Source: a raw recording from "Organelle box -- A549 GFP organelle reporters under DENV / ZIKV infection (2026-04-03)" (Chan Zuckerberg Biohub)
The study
Live A549 human lung adenocarcinoma cells, each well carrying one GFP-tagged organelle marker, were imaged in 3D every 6 h on a spinning-disk confocal under four conditions: two uninfected replicate wells, Dengue virus and Zika virus. The collection allows organelle appearance to be compared across these conditions.

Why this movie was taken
It is one of 9 Zika fields (well D2) filmed with this marker; there are also 9 Dengue fields (well C2) and 16 uninfected fields (wells A2, B2). Nobody chose it for what it shows. Left: GFP-tagged NCLN, an endoplasmic reticulum marker, as a maximum projection that may not span the whole cell depth (gamma 0.7; brightest parts can saturate). Right: label-free phase of the same field, one plane, reconstructed from brightfield. Scale 0.352 µm per pixel. Four frames, at 0, 6, 12 and 18 h after the first; filming began a few hours after virus was added, dose not given. No channel reports which cells are infected. Cells can move, divide or detach unseen between frames. Bleaching, drift and focus are uncorrected; fields of one well may overlap and are not independent replicates.

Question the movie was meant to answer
Do the ER marker's distribution and brightness, or the cells' shape and number, change over 18 h in the virus-treated well, and if so how?

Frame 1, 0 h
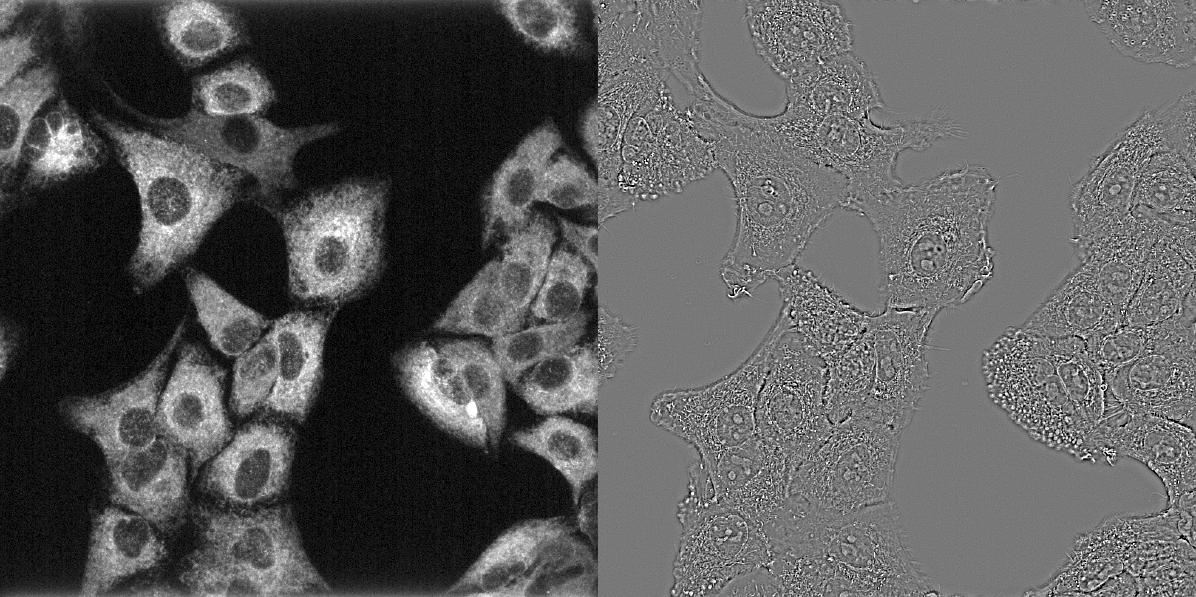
These are A549 lung epithelial cells, growing as spread, partly joined islands with bare substrate between them. NCLN (nicalin) is an ER membrane protein. In other work it belongs, with NOMO and TMEM147, to a complex at the translocon that helps ribosomes insert multi-spanning proteins into the membrane. Zika depends on this same organelle: its polyprotein is threaded through the ER membrane, and its RNA is copied in pockets of remodelled ER, often gathered beside the nucleus. The experiment asks whether that takeover becomes visible as the ER being redistributed, or as cells being lost.

A few hours after virus was added, most cells still have an ordinary ER. NCLN fills the cytoplasm as a fine mesh, densest around the nucleus, where a thin rim in several cells fits the ER-continuous nuclear envelope, and thins toward the flat margins. Nuclei exclude most of it, and phase shows intact nucleoli and spread, ruffling edges. Brightness differs between neighbours, probably through expression level or cell thickness.

Two cells stand out: one in the left-hand group has bright ER around dark, vacuole-like spaces beside its nucleus, and one at the edge of the right-hand island carries a compact, intense NCLN deposit. Early infection, stress or tag aggregation could each explain these; no channel identifies infected cells.

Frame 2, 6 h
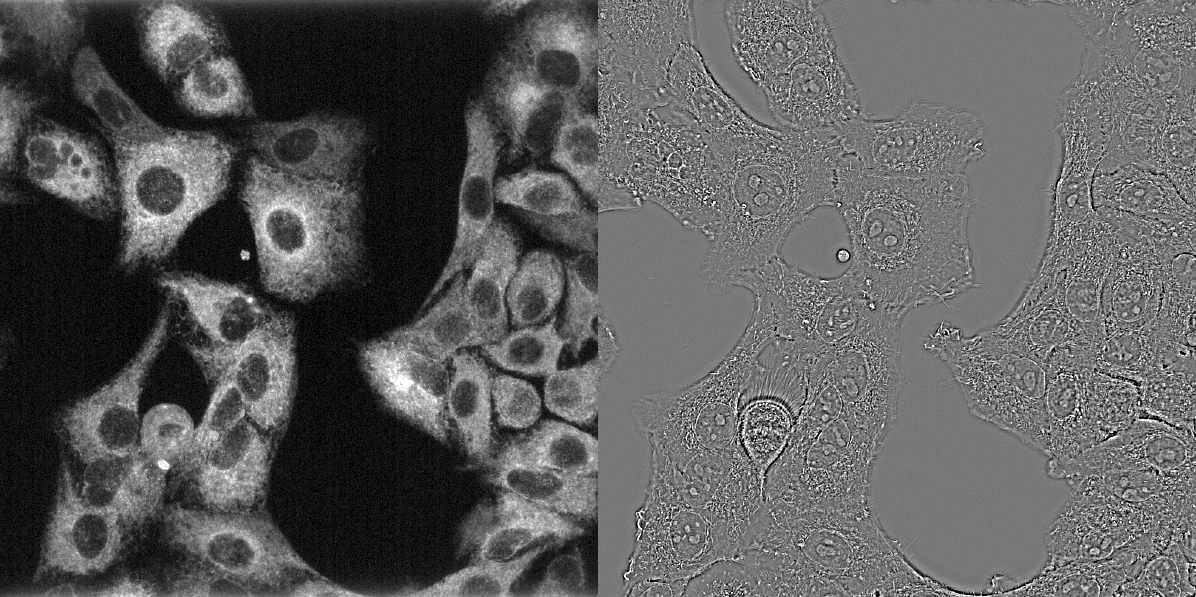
In two cells at the upper end of the right-hand island, newly in view, the ER is now gathered to one side of the nucleus. Each holds a diffuse NCLN concentration (roughly 70-90 µm²) against a displaced, NCLN-poor nucleus, with thinner mesh elsewhere. Zika draws ER into such perinuclear compartments in other work (PMC10754076), but thickness or the ordinary cell centre could also do this, and what these cells looked like earlier is mostly unknown.

Elsewhere cells have kept moving and stayed attached, with no field-wide ER collapse; most carry a mesh thinning toward flat margins, with nucleoli intact in phase. The right-hand island is more closely packed, but division and crawling in from outside the field cannot be separated across a 6 h gap.

At that island's edge, the compact deposit is gone and the bright cell concentrates NCLN in a broad patch beside its nucleus; it was already bright, and overlap or thickness could contribute. The large central cell has a sharper perinuclear ring, perhaps partly focus. The left-hand cell shows round spaces about 4 µm wide that exclude NCLN and have sharp outlines in phase, so these are probably true vacuoles; its larger dark compartments are probably lobes of the nucleus.

In the lower-left group, one cell has rounded up, leaving retraction fibres: mitosis or early detachment, which one frame cannot distinguish.

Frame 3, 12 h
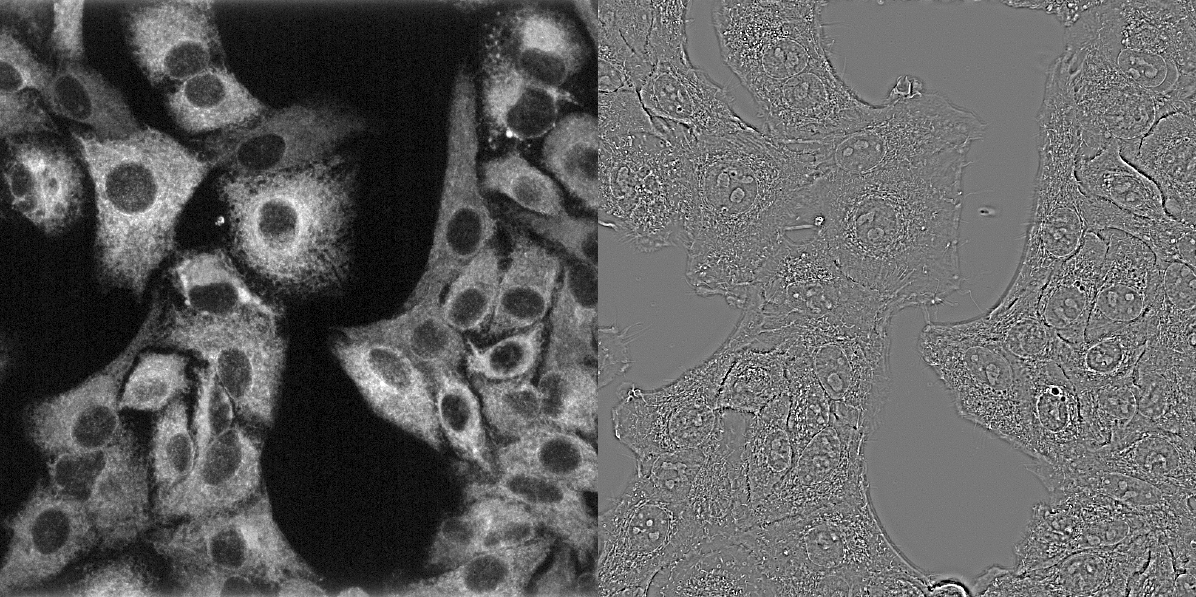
ER remodelling is now clearest in the two cells at the upper end of the right-hand island. Their loose juxtanuclear gatherings have become denser-edged, smoother NCLN masses of roughly 115-135 µm², up from 70-90 µm², one indenting its nucleus, while the cytoplasm beyond is NCLN-poor and scattered with small bright puncta. In other work Zika forms scattered ER clusters that converge into a perinuclear compartment of 50-300 µm², mostly from about 16 h after infection (PMC10754076). This pattern fits that, but ER stress or tag aggregation could also contribute and no channel shows virus.

The cell just below the large central cell packs NCLN into a compact cap against a flattened nucleus, with bright strands along its edges, a possible second site of the same process. The central cell changes less: its perinuclear zone has widened only slightly, and NCLN still runs out through a strand-like mesh toward the cell margin, so its ER is not clearly being drawn inward. The ring's persistence does weaken the focus explanation given at 6 h.

Other changes were not lasting. The edge cell's juxtanuclear patch has given way to a more even mesh, so overlap or thickness now seems likelier there. The left-hand cell's vacuoles are less distinct.

Two compact, attached cells lie near where the rounded cell was, probably its daughters, favouring mitosis over detachment. Most neighbours keep ordinary ER, and no widespread cell loss is visible.

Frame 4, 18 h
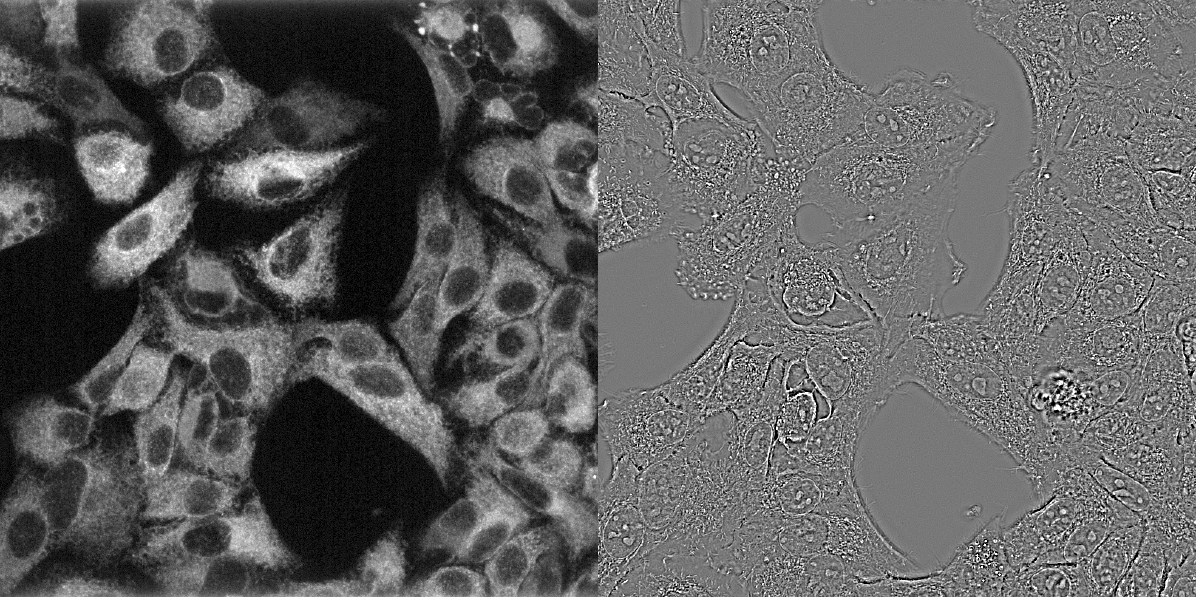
At the upper end of the right-hand island, compact NCLN masses persist for a second frame, so this ER gathering is the most sustained in the field. One cell keeps its mass beside an indented nucleus. Nearby, two more masses sit among lobed dark compartments rimmed by NCLN, one with bright puncta around it, and the cytoplasm there has little mesh left. The lobes are probably misshapen or fragmented nuclei: their NCLN level is close to that of the intact nucleus, and phase shows nucleolus-like bodies in some. Which earlier cell each came from is uncertain. Zika could do this, as could stress or faulty division.

The capped cell's NCLN also persists as a smooth, mesh-poor mass against its nucleus. Phase now outlines a rounded body, about 13 by 15 µm, holding both the mass and the nucleus within a hollow of dim cytoplasm, so rounding, overlap or enclosure by a neighbour could explain the smooth mass as well as packed viral membranes could. A cell in the cluster below shows a similar mass beside a narrowed nucleus.

The large central cell probably divided: two smaller cells occupy its place, and another pair replaces the large-nucleated cell to its left. Mitosis was not captured, but division explains both pairs better than migration. The left-hand cell's vacuoles are distinct again, so they probably persisted.

One granular, refractile body on the right-hand island, without matching NCLN, may be a dying cell or its debris. Elsewhere cells carry ordinary ER and have bridged the islands, without widespread loss.

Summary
NCLN (nicalin) sits in the ER membrane, where other work links it to making multi-spanning membrane proteins (PMC7505659). Zika translates its polyprotein and copies its RNA at this membrane, so infection could reorganise the marker.

At 0 h most A549 cells carried an ordinary ER mesh, densest around the nucleus, in separate islands. One cell already had vacuole-like spaces, and another held a compact NCLN deposit. By 6 h the deposit was gone, one cell had rounded up, and two cells newly in view at the upper end of the right-hand island had ER gathered beside displaced nuclei. At 12 h these gatherings were denser, larger masses with puncta in an ER-poor periphery, a third cell near the centre had capped its nucleus with NCLN, and two compact cells near the rounded cell's position were probably its daughters.

By 18 h the masses persisted, some among lobed compartments that are probably misshapen nuclei. Smaller pairs had probably replaced the central cell and its left neighbour through division, cells bridged the islands, and one granular body may be dying. Most cells kept an ordinary ER.

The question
The movie answers this partly. NCLN distribution changes strongly in a few cells, clearest at the upper end of the right-hand island (6 to 18 h) and in the capped cell (12 and 18 h), while most keep an ordinary mesh. The central cell's ring widened only slightly before its probable division. Median brightness of NCLN-covered area fell about 16% over 18 h, but it fell 18-24% in three uninfected fields, so this fits bleaching, spreading or focus rather than virus. Covered area rose from 45% to 64%, close to the uninfected fields (34-48% rising to 56-71%), with no widespread loss. Juxtanuclear ER masses are not unique to virus: an uninfected field also held several by 18 h. A Dengue field showed many, with lobed nuclei and puncta, so the combination is suggestive. Whether Zika caused it here cannot be decided: infected cells are unmarked, and few fields were compared.

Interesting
1. The cells at the upper end of the right-hand island may be building Zika replication compartments. Their ER masses grew from roughly 70-90 to 115-135 µm² between 6 and 12 h as puncta appeared in the periphery; in other work flavivirus ER clusters converge into perinuclear compartments of 50-300 µm² (PMC10754076). Confidence is moderate for the ER gathering, low for its cause. dsRNA or NS3 staining, a DNA dye for the lobed compartments, and imaging every few minutes would test it.

2. The capped cell may be one cell enclosing another. At 18 h a rounded phase body holding the nucleus and its smooth NCLN mass lies within a crescent-like gap. Overlap, or simple rounding with packed viral membranes, also fits; rounded cells in an uninfected field look similarly smooth. Confidence is low; a plasma-membrane dye with full z-stacks, plus dsRNA staining, would separate them.

3. The left-hand cell's vacuoles probably last 18 h without killing it. Zika can cause ER-derived vacuolation ending in paraptosis-like death in other work (PMC6971992), but these were present in the first frame, and the cell's largest dark compartments are probably nuclear lobes. Persistence is moderately likely; their origin is unknown. Luminal-ER and LAMP1 markers, dsRNA staining and vacuole counts in uninfected wells would test this.

